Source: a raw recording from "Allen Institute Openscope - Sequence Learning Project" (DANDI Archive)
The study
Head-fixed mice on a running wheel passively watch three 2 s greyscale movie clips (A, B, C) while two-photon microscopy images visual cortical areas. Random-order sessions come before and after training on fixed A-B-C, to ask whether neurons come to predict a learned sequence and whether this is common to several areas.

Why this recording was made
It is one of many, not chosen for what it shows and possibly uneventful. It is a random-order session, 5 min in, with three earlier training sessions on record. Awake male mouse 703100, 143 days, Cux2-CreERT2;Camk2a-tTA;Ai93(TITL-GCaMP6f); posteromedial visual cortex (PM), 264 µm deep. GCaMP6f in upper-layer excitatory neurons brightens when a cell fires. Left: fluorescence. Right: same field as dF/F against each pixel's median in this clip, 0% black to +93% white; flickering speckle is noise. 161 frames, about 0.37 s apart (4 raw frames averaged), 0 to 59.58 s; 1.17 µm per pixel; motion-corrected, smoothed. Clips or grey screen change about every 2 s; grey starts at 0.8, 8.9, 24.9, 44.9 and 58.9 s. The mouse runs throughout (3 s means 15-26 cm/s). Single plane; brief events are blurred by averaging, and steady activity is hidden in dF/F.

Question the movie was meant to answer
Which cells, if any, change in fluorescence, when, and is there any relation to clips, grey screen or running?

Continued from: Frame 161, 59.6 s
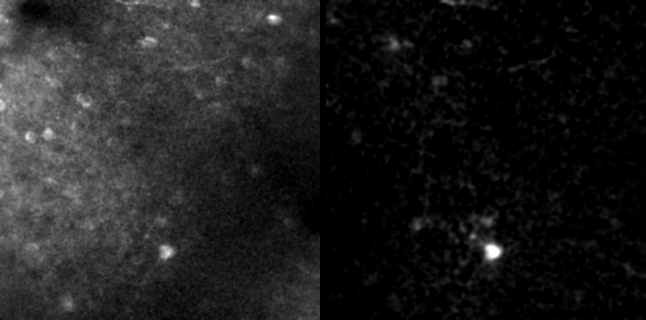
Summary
Upper-layer excitatory neurons in PM combine visual input with movement and arousal signals. Spikes let calcium in, GCaMP6f brightens, and the signal fades as calcium is cleared. Through this minute of running, small, mostly different groups of neurons fired in turn, about three clearly active sites at a time and never more than eleven of 127. One neuron dominated at 0.0 s, with calcium in its dendrites, and fired again at 30.2 s. Successive groups followed from 5.2 to 7.4 s. A ring-shaped upper-left neuron first rose at 5.2 s, saturated at 6.3 s and filled its dendrites at 7.4 and 11.2 s; dendrites lost their signal before the soma. The bursts with radiating dendrites at 23.5 s, 36.9 s and 49.5 s came from three other neurons. Lulls fell at 28.7 and 33.1 to 33.9 s within clip B, whereas several cells fired during grey at 1.5, 26.8 and 45.4 s. Two lower neurons were firing strongly by 54.4 s, and one lower soma fired strongly in grey at 59.6 s.

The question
Mostly yes for which cells and when; partly for clips. Dozens of somata brighten briefly, as at 6.7, 20.1 and 36.9 s. The upper-left neuron prefers clip C: its mean dF/F was about 40% in C against 2 to 4% in A, B and grey, more than shuffled clip labels give (p < 0.001). It rose in six of seven showings, strongly from 4.8, 6.9, 10.9 and 22.9 s, weakly from 16.9 and 52.9 s and not from 18.9 s, with one weak rise in B (27.6 s). C also recruited the most cells, about 5 at a time against 3 in A and grey and 2 in B, though six of its seven showings came in the first 25 s, so slow drift could contribute. Most other cells were unreliable: the repeat of C at 6.9 s re-engaged only two of about a dozen. Even so, more sites varied with the stimulus than chance predicts (26 of 135, against at most 13 when the clip labels were shifted in time), and activity patterns were slightly more alike for repeats of one stimulus than for different ones (mean correlation 0.08 against 0.01). In V1 of the same mouse the same measure gave 0.48 against -0.03, so clip coding in this PM plane is real but weak; depth and time in session also differ.

Grey neither silences the slice nor drives one consistent group of somata. A point-like spot smaller than a soma did brighten in all four complete grey periods, peaking 0.8 to 1.6 s after onset; its sharp, dark-flanked shape leaves an imaging artefact possible. Population activity did not clearly follow running speed in 3 s means (rank correlation -0.37, p = 0.11), and there was no rest for comparison. Learned anticipation cannot be judged; where the upper-left neuron's start could be timed against the change, at 11.2 s, it followed the clip.

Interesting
First, a soma near the top right stays bright in raw fluorescence throughout yet never exceeds about 11% dF/F. It could fire steadily, express more sensor or be unhealthy. The observation is firm, the cause unknown. Targeted electrical recording, or a check for sensor filling the nucleus, would help separate these.

Second, one thin neurite lights up repeatedly, most clearly at 3.0, 5.2, 36.1 and 38.0 s. At 36.1 s it joins a bright compact body that may be its parent, but at 3.0 and 38.0 s it brightens without that body. It may be a branch with local calcium signals, a process of another neuron, or a structure brought into focus. Other structures brighten with it and none clearly dims, which makes a depth shift less likely but does not exclude it. Multi-plane imaging with a calcium-insensitive label would test this.

Third, of the eight frames with no clearly active site, six fell during clip B; the others came at 4.8 s, as B gave way to C, and at 47.3 s in A. B may drive these cells weakly, or excitability may have dropped by chance. Isolated single spikes are often missed at this imaging scale (PMC8060029), so a lull is not proof of silence. Whole-session activity with pupil size would distinguish these.

